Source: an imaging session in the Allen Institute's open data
# When the mouse runs, primary visual cortex changes its gain and its line of sight

Running is often described as a volume knob for the visual cortex of the mouse. The excitatory neurons recorded here fit that description poorly. Running more than doubled their activity during flashed photographs, barely changed it during a film, and lowered it in front of a grey screen. Running also moved the eye. When the mouse set off, its gaze usually jumped a few degrees and tended to stay shifted until it stopped, carrying the cells' receptive fields along. Among a sparsely active population, twenty cells did the opposite of their neighbours and fired most when there was nothing to see.

## The circuit and the experiment

Layer 2/3 of the primary visual cortex receives signals from the eye by way of the thalamus and layer 4, and sends its output to higher visual areas. Each of its excitatory neurons has a receptive field, a small region of the visual scene that drives it. Local inhibitory neurons set how strongly it answers, according to what surrounds that region and how aroused the animal is.

This session from the Allen Institute's V1 Deep Dive followed 1,438 excitatory neurons for an hour in a male mouse nearly four months old. The cells lay 146 to 226 µm deep, in six planes imaged six times a second; a cell seen in several planes counts once. They carried the calcium indicator GCaMP6s, which brightens when a neuron fires. "Activity" below means firing inferred from that brightening.

The head-fixed mouse had no task and could run at will. In separate blocks, it saw drifting gratings that filled either the screen or a 30° patch, sparse black and white squares, sets of 12 and 118 photographs replaced about three times a second in fixed sequences, 30 showings of a 30-second film, and five minutes of plain grey. It ran 39% of the time, typically at 43 cm/s, with its pupil about a third wider than at rest. Because it both ran and rested during every kind of stimulus, the same cells can be compared in all combinations.

The ordinary visual properties were present. Responses rose within about 0.2 s of a stimulus, and receptive fields formed an orderly map across the tissue. Against shuffled trials, 62% of cells followed the film reliably, 42% were tuned to the grating patch, 30% had a mappable receptive field, 24% distinguished photographs and 23% were tuned to full-screen gratings. In all, 89% passed at least one of these tests and 1% passed all five. These are lower bounds, especially for the film and photographs, because weak responses are easily missed.

## Running amplifies photographs far more than film

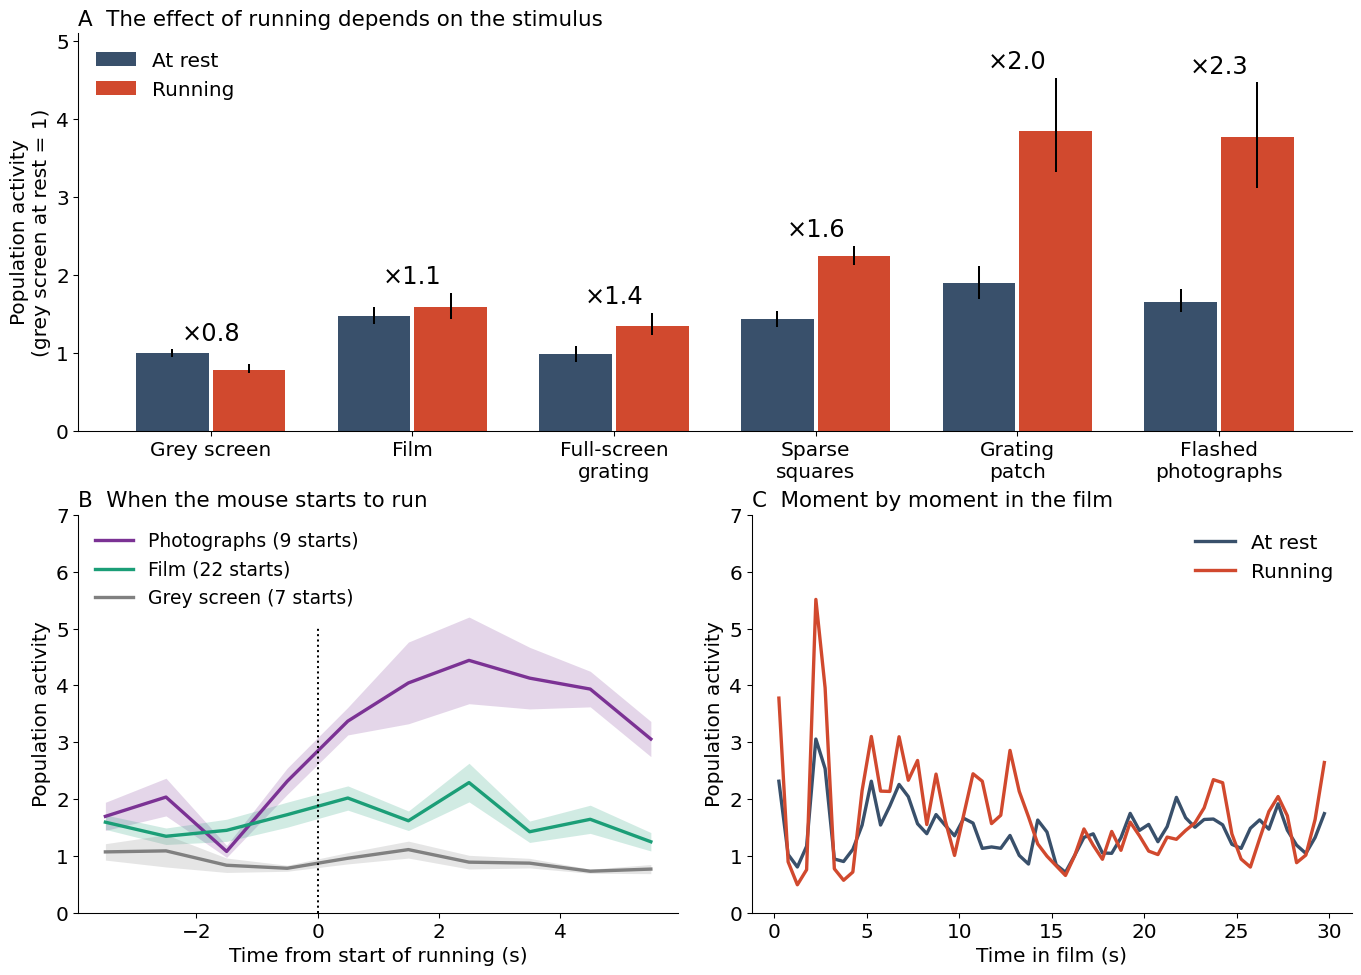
At rest, photographs and film drove the population about equally, to 1.7 and 1.5 times its grey-screen level. Running pulled them apart (panel A). It multiplied activity by 2.3 during photographs (95% interval 1.9 to 2.7) and by 1.1 during the film (1.0 to 1.2). The factor was 2.0 for the grating patch, 1.6 for sparse squares and 1.4 for full-screen gratings (1.8 in one block and 1.1 in the other). On grey it was 0.8 (0.7 to 0.9). There, running significantly quietened 11% of cells and excited fewer than 2%.

The difference arose within single neurons. The 214 cells that responded reliably to both photographs and film gained 2.5-fold in the first case and hardly at all in the second. The contrast held at all six depths, at similar running speeds, with eye position matched, and away from rapid eye movements. Slow drift is an unlikely cause, since film and photograph blocks alternated and activity climbed within a second or two of the start of a run (panel B). The photograph result does rest on only 13 bouts of running, 95 seconds in all.

The extra firing carried information. The population's response to a single flash identified which of 118 photographs had appeared on 67% of running trials and 44% of resting trials. For the film, it identified the correct half-second out of 60 about equally in the two states: 83% running and 86% resting.

The film was not wholly immune. The mouse tended to run during its quieter stretches, and comparing identical moments raises the factor to 1.17. Activity was also 1.4 times higher in the first three seconds of a run (1.2 away from eye movements), before settling back. Running nearly doubled the film's largest response peak while leaving the troughs low (panel C), although the general trend for stronger moments to gain more was only marginal.

Running and arousal cannot be fully separated here. In the resting mouse, a wide pupil went with only 13% more activity during photographs and 22% more during the patch than a narrow one. Yet across all patch trials, allowing for both pupil size and eye position cut the running factor to about 1.4.

Other work has shown that the effect of locomotion on these cells and their inhibitory neighbours differs between darkness and visual stimulation (Pakan and colleagues, 2016). This session shows a large difference between two kinds of natural scene. One guess is that the running state lowers background excitation while strengthening responses to abrupt or localised input. A new photograph every third of a second would keep providing such input, whereas a continuous film would let adaptation and inhibition catch up. The two stimuli also differ in content, so timing is not proven to be the cause.

## A full-screen grating drives far less activity than a patch

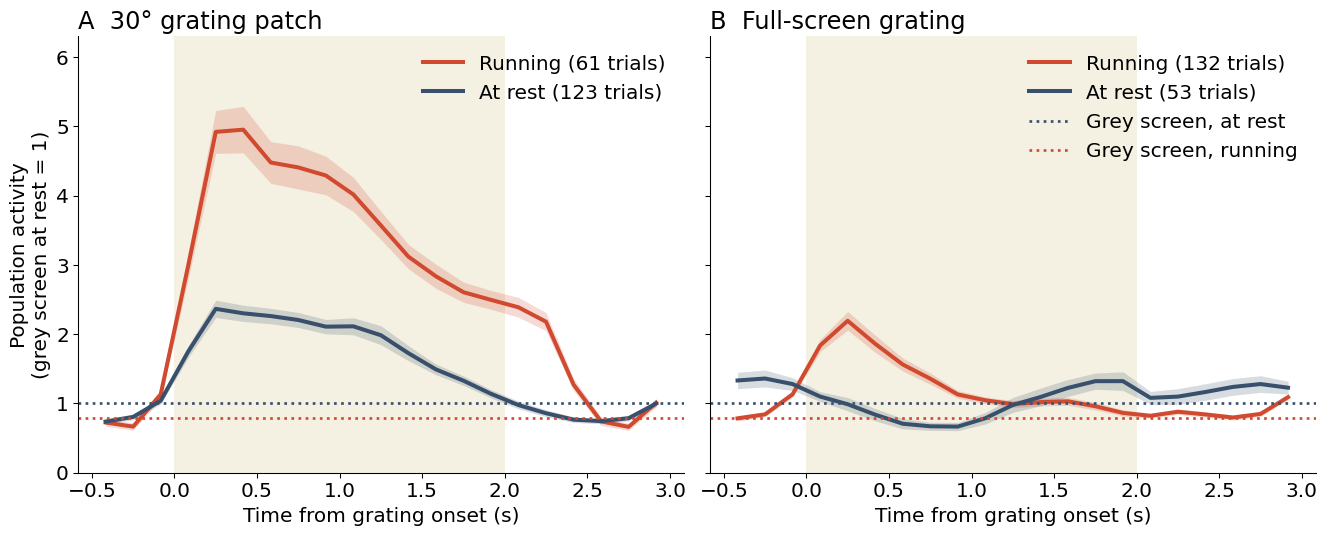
The 30° patch covered most of the mapped receptive fields and drove the population well: 1.9 times the grey-screen level at rest and 4.8 times the running grey-screen level during running. Extending the same grating over the whole screen removed most of this response. In the resting mouse, a full-screen grating at 80% contrast produced the same average activity as blank grey (the dark dotted line). That average hid opposite changes: the fifth or so of cells tuned to it doubled their activity, while the others fell by nearly 30%. In the running mouse, it produced a brief burst that largely faded within about a second.

This is surround suppression, and it changed which cells fired as well as how much. Of 752 cells tuned to either grating, 57% responded at least twice as strongly to their best patch as to their best full-screen grating, and 23% showed the reverse. Across all cells, the strength of the response to one was only a weak guide to the other (rank correlation 0.27). Some of the apparent preference for large gratings reflects a patch that missed the cell: among cells with well-centred fields, only about one in eight preferred the full screen.

Electrical recordings have found that locomotion weakens surround suppression (Ayaz and colleagues, 2013). Here suppression was strong in both states, and whether running eased it depends on what is counted. Total full-screen activity was 53% of patch activity at rest and 35% during running. Counting only the rise above grey reverses the order: the full-screen response grew from nothing at rest to 18% of the patch response during running. Each change was clear in only one of the two pairs of grating blocks, and image brightness was unsteady during the first pair, so this session does not settle the question.

A likely contributor to the suppression, besides any inherited from earlier in the pathway, is somatostatin-expressing inhibitory neurons, which pool activity over a wide area of layer 2/3. Locomotion is known to increase their responses to large stimuli, while increasing the responses to small stimuli of the VIP neurons that inhibit them (Dipoppa and colleagues, 2018). That arrangement could let running amplify a patch while keeping a large grating in check. Neither inhibitory type was recorded here.

## Running moves the receptive fields

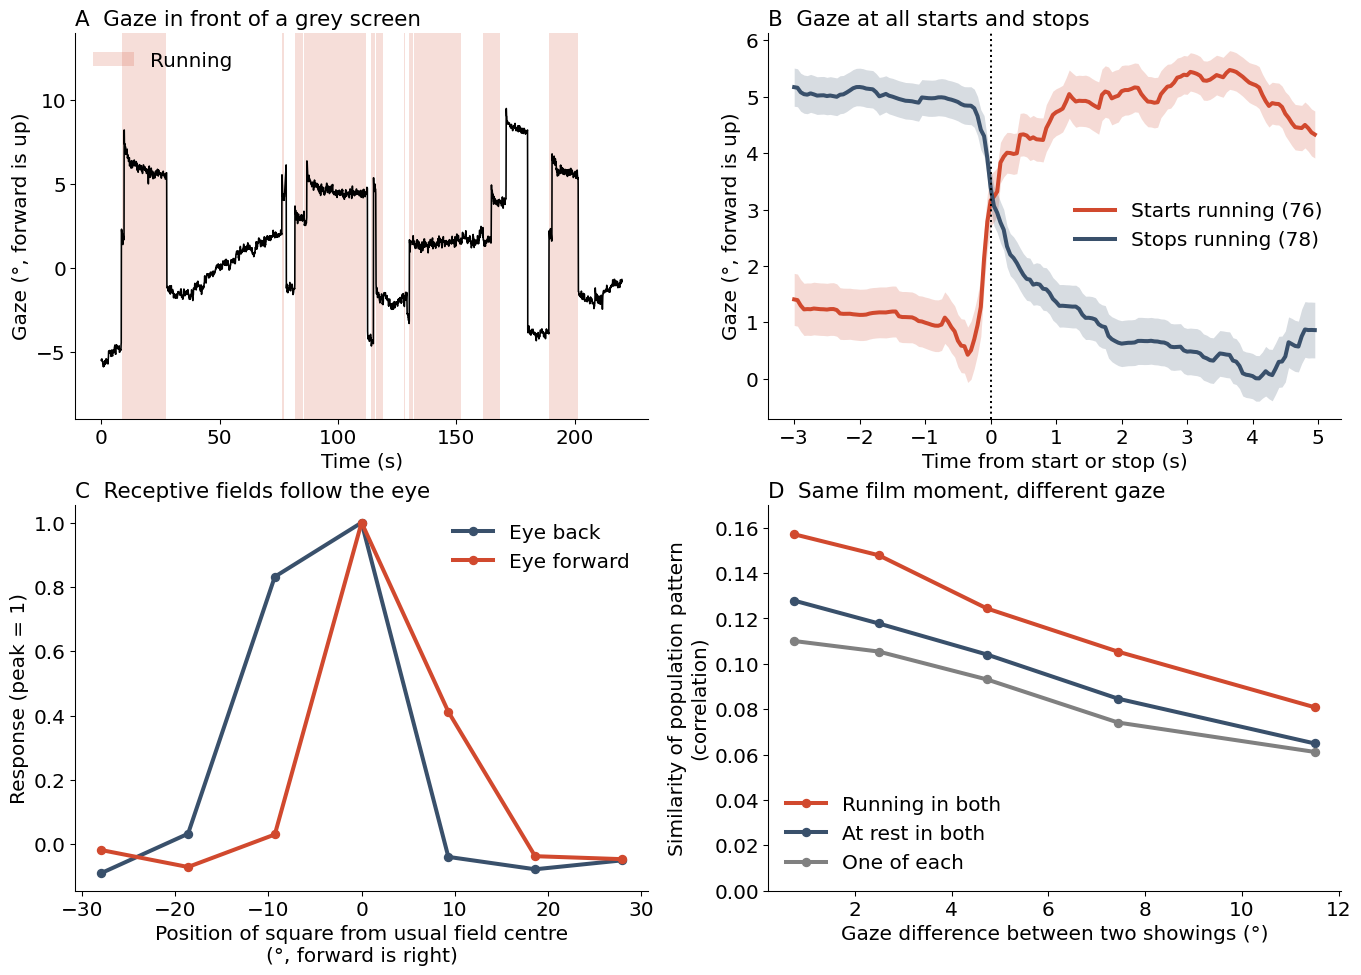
The eye favoured different, though overlapping, positions during running and rest (panels A and B). On average it sat about 4.5° further forward during running. "Forward" is inferred from the usual placement of the screen, and eye angles are scaled from how far the receptive fields moved, assuming the standard 9.3° mapping squares. The change came by saccades, rapid jumps of typically 6° to 7°, of which 326 were detected. Of the saccades made near the start of a run, 80% went forward. Of those near a stop, 93% went back. The pattern persisted on a grey screen, so it needed no visual target.

Receptive fields moved with the eye (panel C). Between the most backward and most forward thirds of eye positions, the average field shifted about 7° across the screen. Allowing for eye position improved the prediction of held-out responses in 85% of the 433 mapped cells, whereas eye positions taken from the wrong times made prediction worse. Fields shifted by a similar amount per unit of eye movement within running and within rest. The neurons also showed the running posture without the eye camera: their fields lay on average about 4° further forward when the mouse ran.

The mechanism needs nothing more than fields fixed to the retina, but its consequences can pass for a change in gain. In the resting mouse, a 5° forward shift went with 44% larger patch responses in the third of the tissue whose fields lay furthest behind the patch, presumably because it brought them onto the stimulus. In the third already looking at the patch, the change was a non-significant 7%. Matching eye position reduced the running factor for the patch from 2.0 to 1.8. Gaze therefore supplies a small part of the amplification, and most of it remains.

Why the eye takes up this posture is unknown. It may be part of a motor programme for looking ahead during locomotion. Only one eye was filmed, so the two eyes could have been converging or turning together.

## A few degrees of gaze outweigh half an hour

The same moment of film never evoked quite the same pattern of active cells twice, and eye position explained part of the difference (panel D above). In the resting mouse, two showings viewed with gaze within 1.5° gave patterns that correlated at 0.13, with every cell weighted equally. With gaze more than 9° apart, the correlation halved to 0.065. During running it fell likewise, from 0.16 to 0.08. Shuffling the eye records between showings abolished the relation.

Time mattered much less. The two film blocks were about 29 minutes apart, and that separation cost about 0.01 in correlation, as much as a gaze difference of about 2°. Gaze also accounted for about half of the extra mismatch between a running and a resting showing.

These neurons probably seemed less reliable than they were because a shifted eye put different details into their small fields. The correlations are low partly because many cells were barely active at any one moment. When the strongest responses are allowed to dominate, resting showings correlated at 0.55 with matched gaze and 0.32 with distant gaze. Sparse firing and measurement noise presumably supply much of the remaining mismatch.

## Saccades bring a burst of their own

Saccades were followed by a brief excitation of the circuit. In the half-second after one, activity during the film was 1.8 times that at the same film moment on average. The factor was 1.9 for the 24 saccades that fell well away from any start or stop of running. Across the session, 23% of cells increased their activity after saccades more than chance allows, although that figure may include cells responding to accompanying body movements.

An image sweeping over the retina is the obvious cause. It may not be the only one, because activity also rose 1.45-fold after the 19 saccades made on grey. Other work has shown that the pulvinar nucleus of the thalamus sends visual cortex a non-visual signal about saccades (Miura and Scanziani, 2022). The grey-screen response fits such an input, but the edges of the screen remained visible and the body often moved too, so this session cannot establish it.

## Large events are rare and unevenly shared

The median cell produced one large calcium transient, a peak at least four times its noise, about every two minutes. The busiest produced four a minute, and the most active tenth of cells supplied 30% of all such events. A typical transient brightened the cell by 66% and lasted about 1.3 s at half height; one in a hundred exceeded 330%. Downward deflections of the same size were almost absent, so these were not noise. They probably represent bursts of spikes, with many single spikes going unseen.

A flashed photograph was followed by a large transient in about 0.5% of cells at rest and 1.1% during running, or roughly 7 and 16 neurons in this volume. Running raised the rate of these events 2.3-fold during the 118 photographs, and their median size by a fifth. It may have made bursts more frequent or simply larger: doubling the size of every resting transient would give much the same result, by lifting small ones above the noise. In either state, each picture drew a strong response from only a handful of cells, probably because inhibition keeps most of the others well below threshold.

## Twenty cells prefer an empty screen

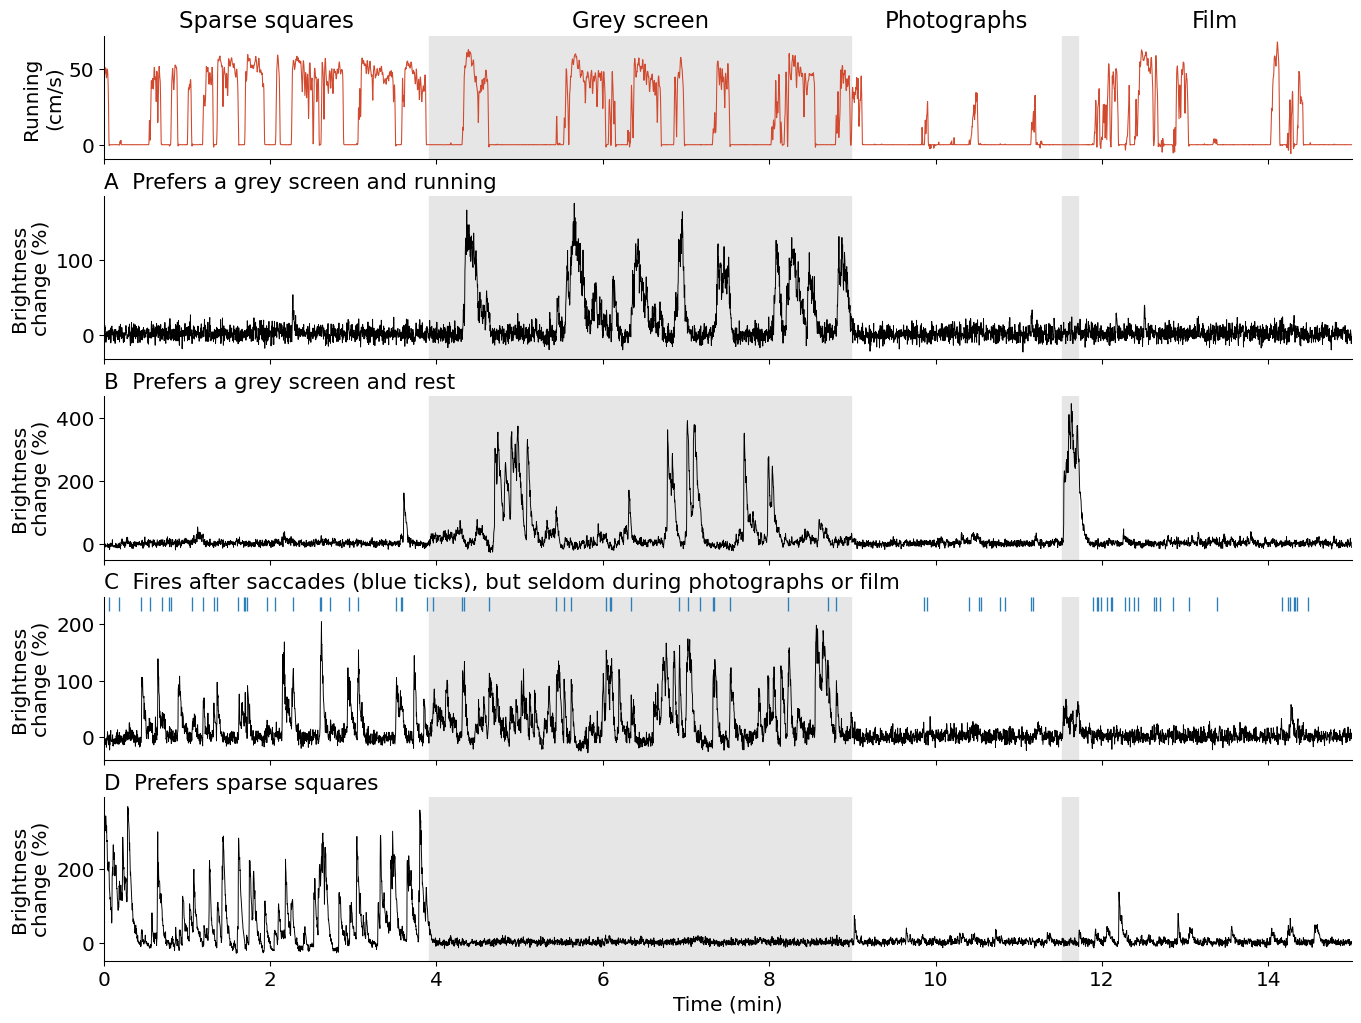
During five minutes of grey, 76% of cells produced no large transient at all. Twenty cells, 1.4% of the population, produced a third of the transients that did occur. They were the extreme of a continuum, picked out as repeatedly active on grey at more than three times their level during stimuli, and the preference held in independent data. In the short grey pauses between later blocks, 19 of the 20 were again more active than during stimuli, by a median factor of 3.4. For other cells the factor was 0.6. The twenty were scattered over all six planes.

They divided by behavioural state: seven preferred running and eight preferred rest. Cell A was nearly 40 times more active during running than rest on grey, yet running in front of a pattern evoked less than a twentieth of that activity. Cell B was its complement, about ten times more active at rest. Cell C fired after 11 of 13 forward saccades on grey, against a chance rate of about one in eight, but after only 3 of 61 during the film. It also fired after more than half of those made during sparse squares, which leave most of the screen grey. Brain movement is an unlikely explanation, since the mouse ran and moved its eyes during the film too.

For comparison, cell D is a specialist of the opposite kind, silent on grey and vigorous during sparse squares. It was one of 49 cells that were over three times more active in each block of squares than during any other stimulus. All but one of them had a mappable receptive field.

The grey-preferring cells resemble the "suppressed-by-contrast" neurons known from the retina onwards. VIP interneurons in this cortex are likewise active during running and suppressed by high contrast (Millman and colleagues, 2020), but the genetic label here marks excitatory cells. A plausible guess is that these few neurons receive strong input about movement or arousal, and that inhibition recruited by visual patterns normally hides it. If so, they report on the animal's own state most plainly when the scene is empty.

## What this session shows

In this one mouse, the response of layer 2/3 depended jointly on the kind of stimulus, the state of the animal and the direction of its eye. No single running gain described the cells, and part of what looked like gain or unreliability was a change in what they were looking at. Those are measurements. The roles given to inhibitory neurons, adaptation and the pulvinar are interpretations drawn from other work, and whether other mice show the same gap between photographs and film remains to be tested.

